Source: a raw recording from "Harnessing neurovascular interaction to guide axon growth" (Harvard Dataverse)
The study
The authors grow microvessels from human brain endothelial cells (hCMEC/D3, unlabelled) and GFP-labelled human brain pericytes in a collagen/hyaluronan gel inside a microfluidic device, as part of work on spinal cord repair. No neurons or axons are described in this assay.

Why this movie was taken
It is one of many fields recorded for a barrier assay. 4-kDa FITC-dextran is perfused through the gel, outside the vessels, with or without thrombin. The file name says static (read as cultured without flow) and names no thrombin. Culture age is day 5 per the paper; pump rate is unrecorded. GFP and dextran share one grey 488 nm channel: pericytes are bright cells, dextran is diffuse signal, and places without dye look dark. One confocal plane, 0.82 µm per pixel (field about 630 µm), 72 frames 60 s apart: frames 1-60 are 0-59 min and, after a pause, frames 61-72 are 65.4-76.4 min. Time 0 is frame 1; perfusion onset is unrecorded. Contrast is fixed (gamma 0.7), with smoothing and shrinking. Frames are not registered, so gel or focus drift can move cells or take them out of plane. The field may not contain a lumen.

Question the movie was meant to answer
How does dextran signal change over time in the gel and inside any vessel lumens?

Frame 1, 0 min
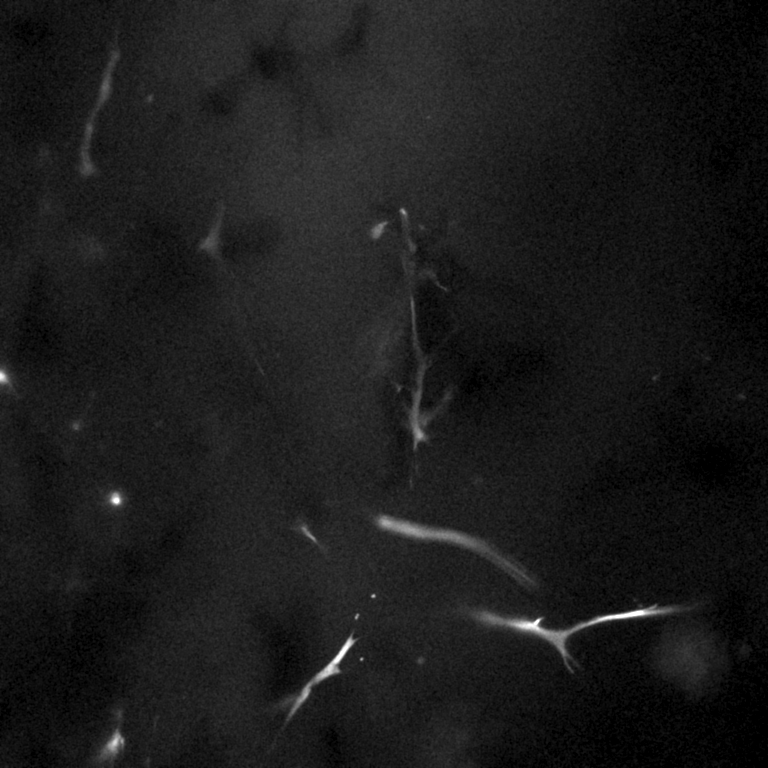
This gel holds a simplified brain capillary bed: unlabelled endothelial cells that can join into tubes, and GFP-labelled pericytes that, in the brain, wrap those tubes and help keep their junctions tight. Tight junctions normally limit passage between endothelial cells, while the collagen/hyaluronan matrix is porous enough for 4-kDa dextran to diffuse hundreds of micrometres in tens of minutes. Because dye arrives from outside, the assay asks whether a lumen stays dark as the surrounding gel brightens; thrombin, which loosens endothelial junctions in other work, is not named for this field.

At this moment the pericytes are well spread, with long thin bodies and branching processes, a shape that fits cells gripping matrix or lying along vessels. A few compact bright spots may be rounded cells or debris. The gel carries only a weak, uneven haze, somewhat stronger in its upper middle and fainter toward the right, so dextran is probably sparse or just arriving, although background could contribute.

Dark patches lie beside the long, many-branched central pericyte and a smaller one nearby. They could be lumens or unlabelled cell bodies that exclude dye; with so little dextran and no endothelial label, this frame cannot distinguish these or show barrier function.

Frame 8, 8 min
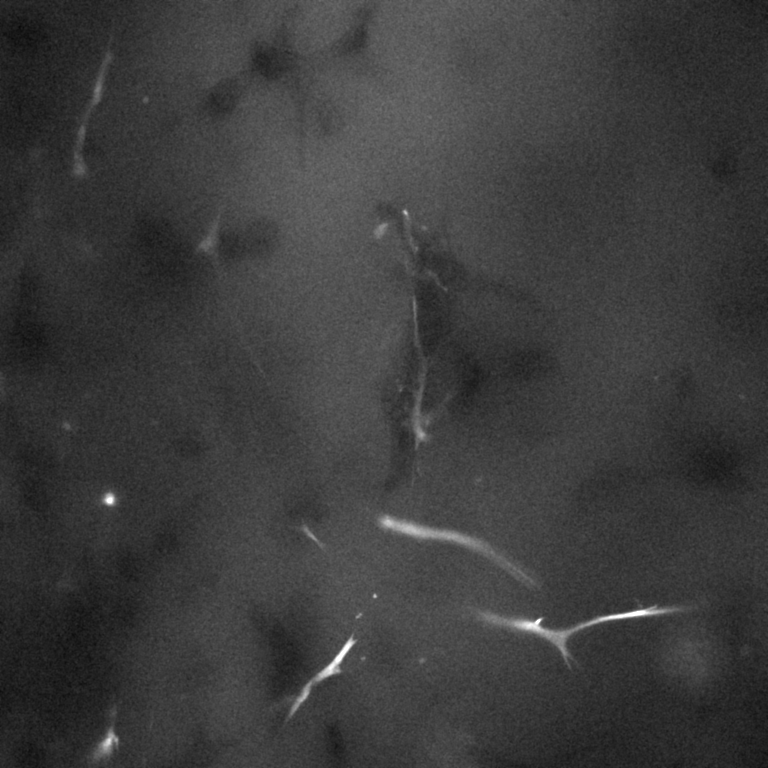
Dextran is now spreading into the gel while unlabelled structures take it up more slowly or exclude it. The matrix signal climbs steadily over these 7 minutes, still strongest in the upper middle but now rising severalfold toward the right as well. This supports arriving dye rather than fixed background. A broad rise without a sharp front fits diffusion of a small dextran through open matrix, perhaps helped by slow flow.

Against the filling gel, a dark, irregular strip roughly 200 µm long emerges along the central pericyte, and a cluster of dark bodies with thin extensions appears near the top. The strip could be a pericyte-associated vessel, which would fit a barrier, but endothelial cell bodies also exclude dextran, and no clear wall or lumen is resolved.

The pericytes largely keep their shapes. Those on the left move outward together by 5–6 µm, carrying a bright cell at the margin out of view, while the central ones move about 1 µm the opposite way. Cells on either side parting like this points to the gel stretching between them, not to migration.

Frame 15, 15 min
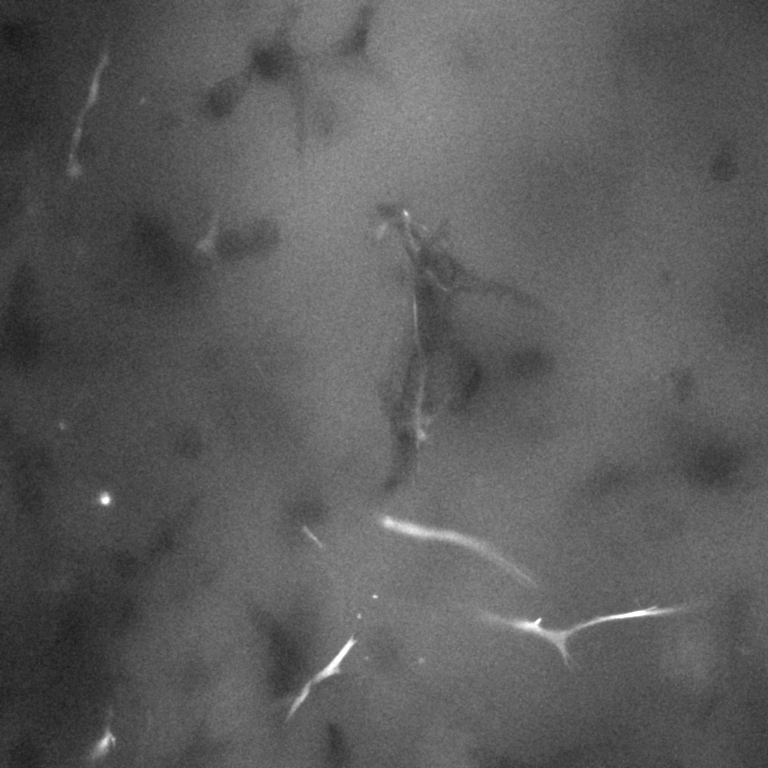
Dextran is filling the matrix quickly, and its contrast now points to endothelial cells more than to a clear lumen. Over these 7 minutes the gel signal rises by about three quarters in the upper middle and centre and doubles on the right. The left margin stays dim, yet it gains more than half its earlier signal, so dye is reaching it too. Its dimness therefore looks less like late arrival than like less dye-accessible space, perhaps crowded or out-of-focus cells.

Against the brighter gel, the strip beside the central pericyte resolves into an irregular network: a small ring-like outline near its upper end, and a thin dark process running to the right. The cluster near the top shows dark bodies joined by slender extensions. These shapes fit spread, interconnected unlabelled endothelial cells, so a vessel reading is weaker, though a collapsed or narrow tube remains possible. The dark areas brighten in proportion to the gel, which out-of-focus dye above and below explains, so it does not show a leak.

The central pericyte's shaft and side branches lose contrast as the gel around them brightens. Its body probably excludes dye, which offsets its GFP signal in the shared channel. Left-side pericytes drift together another 3–4 µm outward, again suggesting gel deformation.

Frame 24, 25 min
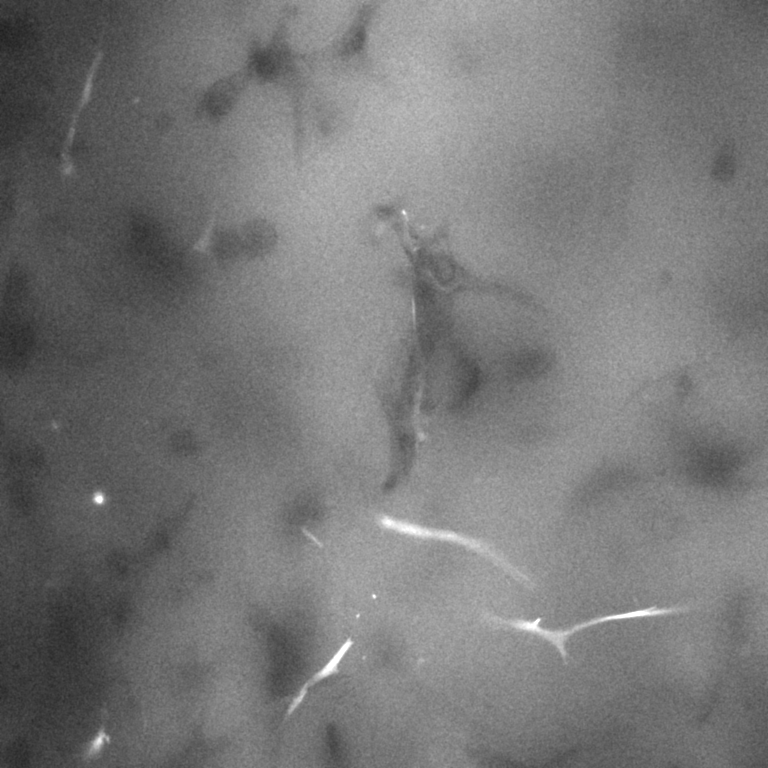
Dextran continues to load the matrix while the unlabelled cells remain less accessible to it. Over these 9 minutes the gel brightens by roughly 40–50% nearly everywhere, the dim left margin included. A dextran this small diffuses fast enough in water to cover about 300 µm in this time (PMC3821608). A margin that stays dim while rising in step is therefore better explained by less dye-accessible space there, such as dense or blurred cells, than by slow arrival.

The paired rounded bodies beside a small left pericyte brighten in step with the gel yet stay about 10% darker. That fits cells excluding dye beneath out-of-focus haze better than a sudden leak. The central network keeps its ring and slender process, consistent with spread endothelial cells. The ring could be a small lumen, a nucleus or a gap between cells, so it still cannot serve as a barrier readout.

Left-side pericytes and a nearby bright spot shift outward together by about 5 µm, central cells 1–2 µm, and the lower-right pericyte less than 1 µm. This graded displacement supports slow gel stretching, probably from swelling or perfusion pressure, rather than migration.

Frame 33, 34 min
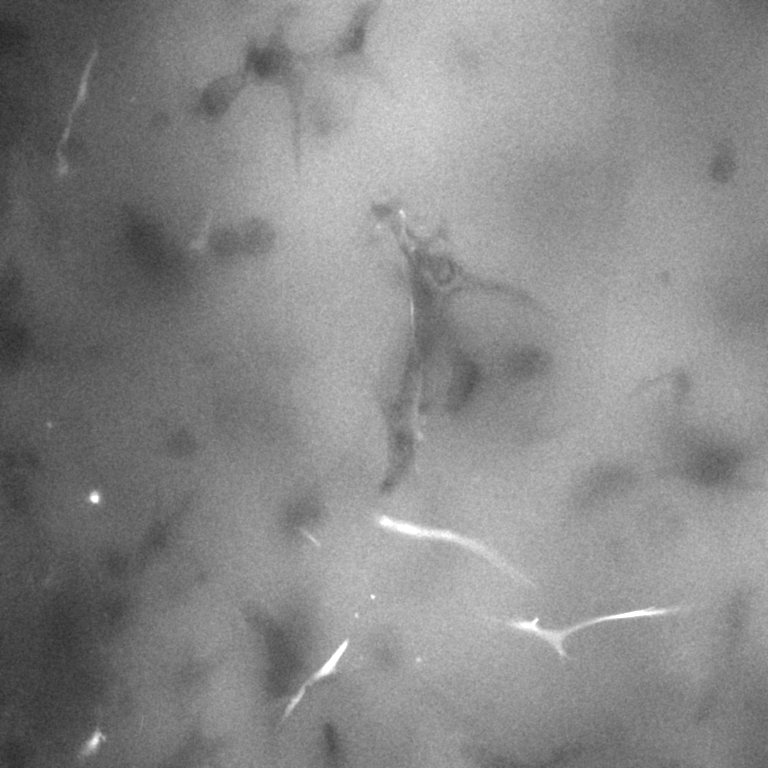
Dextran loading is slowing but still substantial. Over these 9 minutes the matrix signal grows by about a fifth, and by much the same fraction in the upper middle, centre, right and left margin. Dye is thus still accumulating across the whole field at a falling rate, while the left margin stays dim in absolute terms. A margin rising in proportion is unlikely to be waiting for dye; blurred cells or locally less open matrix fit better.

The unlabelled cells still hold their contrast, with no sudden filling. Beside the central pericyte, the patch between the slender process and the dark bodies remains about a fifth dimmer than the gel outside. It could be part of a lumen above or below this plane, but blurred cell bodies explain it equally well without a continuous wall.

The downward process in the top cluster keeps its length. The small GFP pericyte beside the paired bodies stands out less mainly because the gel around it is brighter; its own signal above the gel falls by only a few percent, so no GFP loss or retraction need be invoked. Left-side pericytes move outward another 3–4 µm together, so the gel is still deforming.

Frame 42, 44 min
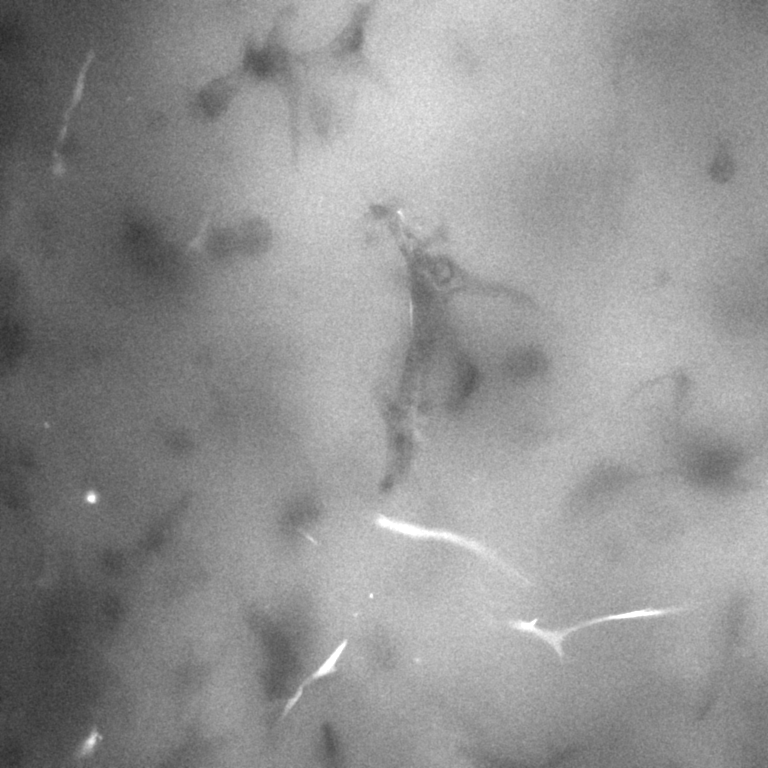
Dextran still accumulates slowly in the matrix. Over these 9 minutes the gel gains about a tenth, by nearly the same fraction in the upper middle, centre, right and dim left margin, so dye supply still exceeds loss and the loading plateau has not been reached. The unchanged pattern again suggests a lasting local difference rather than dye still travelling to the left.

The unlabelled cells stay darker than the gel with no abrupt filling. The central network holds at just over half the signal of the gel beside it, and the ring and slender process persist. No continuous wall encloses the dim patch there, so it still cannot report barrier function.

The top cluster's downward process keeps essentially the same length, while a thin link between two dark bodies on the right becomes clearer. The link probably joins neighbouring endothelial cells already in contact and brought into better focus, rather than a new contact.

Left-side pericytes and the nearby bright spot shift about 3 µm farther outward, while the central and lower-right pericytes each move only about 1 µm the same way. Gel stretching continues, without clear pericyte migration.

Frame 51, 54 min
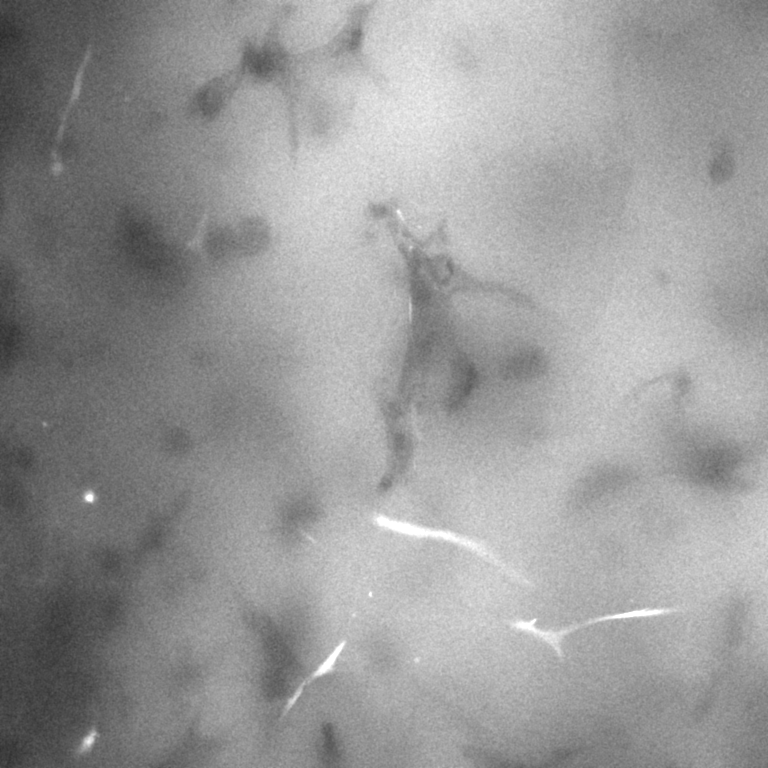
Dextran loading is slowing toward a plateau, with the uneven pattern still in place. Over these 9 minutes the gel gains about 7%, the left margin as much as the middle, so supply still slightly exceeds loss. A 4-kDa dye in open matrix should have smoothed much of a simple difference across this field by now. Dim margins that rise in step with the rest favour blurred cells or less accessible matrix on that side over delay.

The unlabelled cells remain darker than the gel, with no sudden filling. The ring beside the central pericyte keeps its lighter centre, though one side of its rim blurs, while the link between the two bodies on the right fades again as a connection in the top cluster clears. These mixed changes fit focal tilt better than cells breaking or forming contacts.

Left-side pericytes move outward only about 1.5 µm, so gel deformation is slowing too. Still no enclosed lumen gives a barrier readout.

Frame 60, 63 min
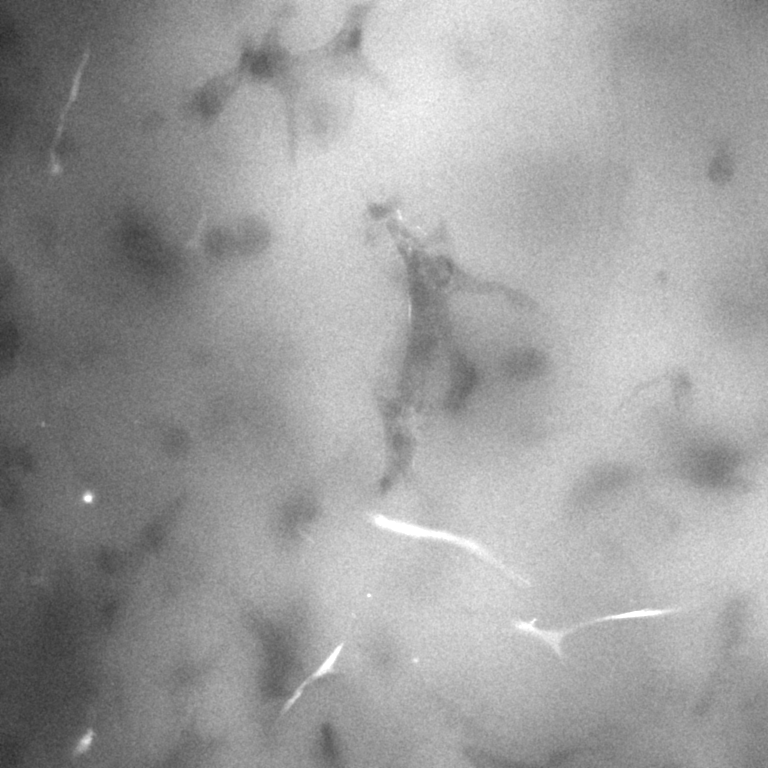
Dextran is approaching a plateau but has not reached steady state. Over these 9 minutes the gel gains another 4–5% in the brighter middle and right, a similar fraction at the left margin, and only about 2% in the dim lower left, so supply still exceeds loss by a small amount. By the recording clock this frame is at 59 min, the last before the pause.

The endothelial-like network still stands out darker than the gel, with no filling event. Its ring loses some of the contrast between its lighter centre and dark rim, and the lower strip is patchier. The small GFP process beside the paired bodies dims by about a tenth, and the top cluster's downward process ends about 5 µm shorter. Slow focal drift explains these joint losses better than a lumen closing or several cells retracting together. The ring alone remains too small and ambiguous to test a barrier.

The left and lower-left pericytes shift another 1–3 µm outward or less sharply defined distances, so residual gel deformation continues. The slender lower-left pericyte does not simply ride along: its upper tip draws back about 4 µm along the cell's long axis while a speck ahead of it stays nearly in place. That could be retraction or the tip tilting out of focus.

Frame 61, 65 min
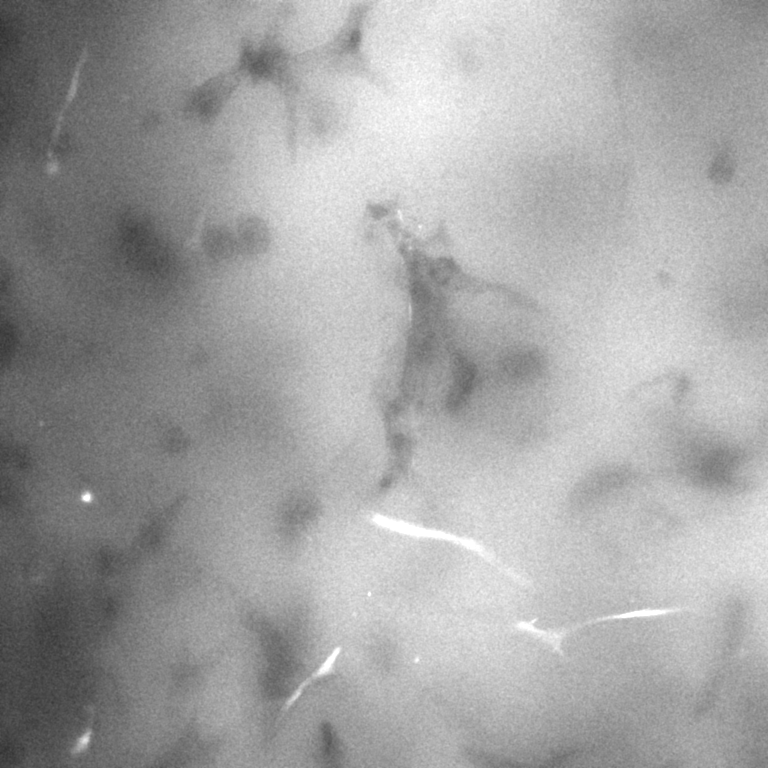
Dextran signal is modestly higher after the pause: about 4–7% brighter across the field, most on the right. Some 6 minutes separate this frame from the one before, so slow loading accounts for most of the gain. The small remainder could be dye that recovered from bleaching while imaging stopped, or a change in supply; nothing in the movie tells these apart. No local pulse or washout appears.

The unlabelled cells still exclude dextran and none fills. The paired bodies remain two adjoining rounded outlines, probably neighbouring cells. The ring loses about half the contrast of its lighter centre, and the centre becomes darker relative to the gel, the opposite of dye entering a lumen. A ring this dependent on focus is still no usable lumen.

The slender lower-left pericyte is shorter at both ends, by roughly 2 µm above and 4 µm below, and the forked lower-right one softens along its branches. A small focal shift across the pause explains both at once, though some retraction of the slender cell is possible. Left-side pericytes and the nearby bright spot move about 1–2 µm farther outward together, while the central pericytes barely move. Spread over the pause this is about 0.2 µm per minute, much as before it, so the gel is still slowly deforming.

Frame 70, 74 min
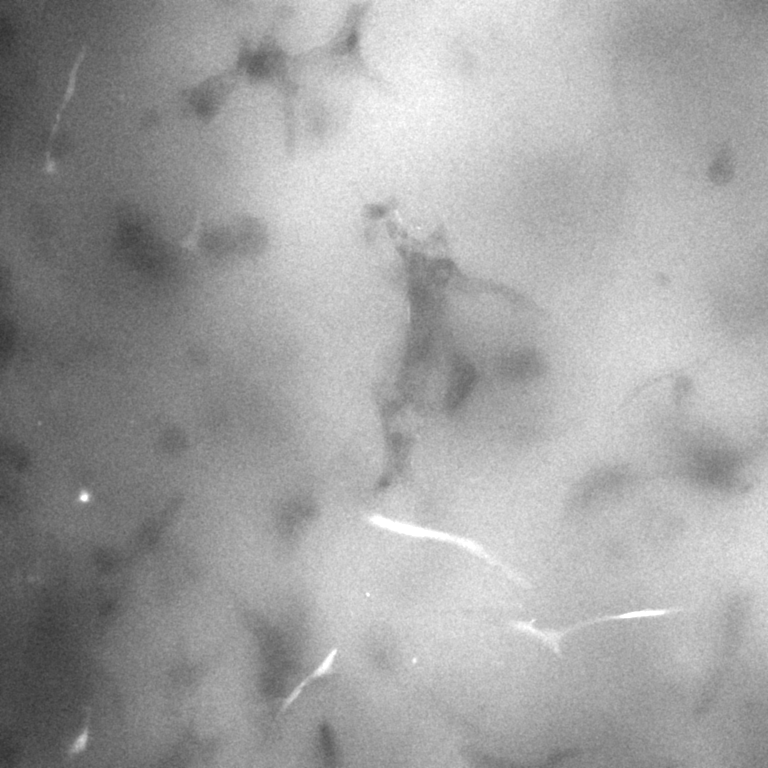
The gel holds its dextran plateau: over these 9 minutes the upper middle, right and left margin stay within about 1–2% of where they were, and the centre slips by about 3%. Supply and loss therefore roughly balance, although slight dye bleaching could hide slow loading. The persistent unevenness cannot be explained simply by dye yet to arrive.

The unlabelled cells stay darker than the matrix and none fills. The paired bodies blur together, and the ring keeps only a faint lighter centre. The small GFP process beside the paired bodies fluctuates from frame to frame and looks clearer at the end, but without a lasting change, so it gives no evidence of growth or of GFP recovery. The upper tip of the slender lower-left pericyte draws back another 2–3 µm, and the top cluster's downward process ends about 4 µm shorter. Unrelated cells losing their ends together fits focal drift at least as well as retraction.

Left-side pericytes and the nearby bright spot move another 2 µm or so outward, and the central and lower-left pericytes now move 1–2 µm the same way, so residual gel movement reaches farther inward. The field thus documents matrix loading and a plateau; without a resolved lumen, it cannot test the endothelial barrier.

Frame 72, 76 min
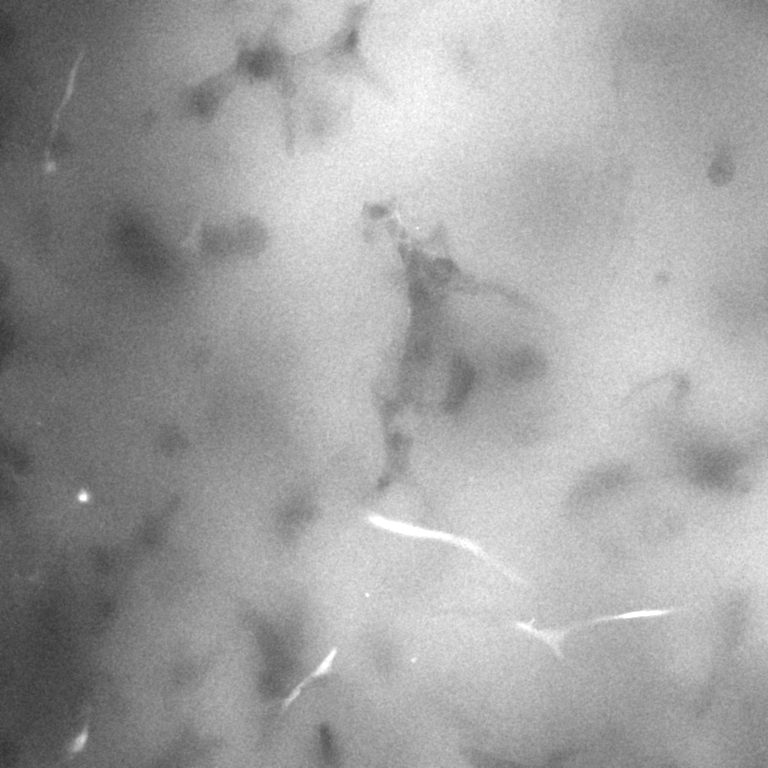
The gel ends the recording at its dextran plateau. The matrix signal changes by well under 1% over these last two minutes, with no pulse and no washout, and the left margin stays dim.

The unlabelled cells still exclude dye and none fills. The central network remains at a little over half the signal of the gel beside it, and the ring keeps only a faint lighter centre that does not change. It could still be a nucleus, a gap between cells or a narrow lumen. The small GFP process beside the paired bodies and the fine side processes of the forked pericyte vary only within frame-to-frame scatter, so nothing here shows growth, retraction or lumen opening.

Left-side pericytes move by about 1 µm or less. Over so short a time this matches the slow drift of the preceding minutes, so the gel is probably still creeping rather than at rest. The stable contrast shows cells that exclude dextran; without an enclosed lumen, it cannot show whether their junctions form a barrier.

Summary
This gel models brain capillaries: unlabelled endothelial cells can form tubes, GFP pericytes support them, and porous matrix carries small dextran to their outer surfaces. By the recording clock, the matrix held little signal at 0 min, reached half its 59-min gain by about 17 min and was still rising by about 0.5% per minute at 59 min. It was 4–7% brighter after the pause and then stayed level from 65 to 76 min. The left margin was always dimmer but filled on nearly the same time course as the rest. Other fields from the same day are not dim on that side, so blurred cells or less accessible matrix are likelier than delay or fixed illumination.

As dye filled the gel, dye-poor shapes appeared: bodies joined by thin extensions and an irregular network along the central pericyte. They probably are endothelial cells that exclude dextran. They brightened in proportion to the gel but stayed darker, and none filled abruptly. Left-side cells moved outward together by 27–30 µm, central cells and the lower-right fork by about 3–6 µm, which fits gel deformation more than migration. It slowed from about 0.8 µm per minute at the start to about 0.2 by 41 min and then continued at that pace. Fine processes lost contrast, probably partly through focal drift.

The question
Partly answered. For the gel, the 0, 23 and 41 min frames show clear dextran loading, and the 65 and 76 min frames show an uneven plateau. For lumens, the movie gives no answer: no continuous endothelial wall encloses an identifiable lumen. From 14 min on, the central network stays near 55% of the signal of the gel beside it, and the paired bodies on the left near 90%. Such constant fractions fit out-of-focus dye around excluding cells rather than slow entry. The small ring, about 20 µm across, has a lighter centre that is clearest from 32 to 50 min and mostly lost after the pause; a nucleus, a gap or a narrow lumen remain possible. Neither an intact nor a leaky barrier can be claimed, and without calibration, perfusion timing or a thrombin comparison, no permeability follows.

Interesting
1. The slender lower-left pericyte appears to shorten from roughly 85 to 65 µm. Its upper tip holds still until about 23 min, then draws back about 14 µm while a speck ahead of it shifts only 1–2 µm along the same line. Cultured brain pericytes can contract within an hour under simulated ischaemia (PMC12202568), so contraction is plausible. However, the top cluster's downward process also loses about 14 µm and the fork's inner arm shortens, so focal drift could mimic it; confidence is low. Registered z-stacks with fiducial beads, with and without a myosin inhibitor, would test it.

2. The central pericyte lies along the unlabelled network, yet most of its GFP outline fades by 41 min. The alignment could be an early pericyte–endothelial contact (moderate confidence). The loss along the shaft follows gel brightening almost linearly, which favours dye masking by dye-excluding cells, though bleaching, focus or retraction could add. Endothelial and basement-membrane staining, plus a separate-colour dextran, would help.

3. Gel displacement is graded and slows as dye loading slows, but a slow creep outlasts the dye plateau. Perfusion pressure or swelling could strain cells during the assay. Movement is clear, but its cause is uncertain. Bead tracking with dye-free perfusion and pump-off controls would separate these.

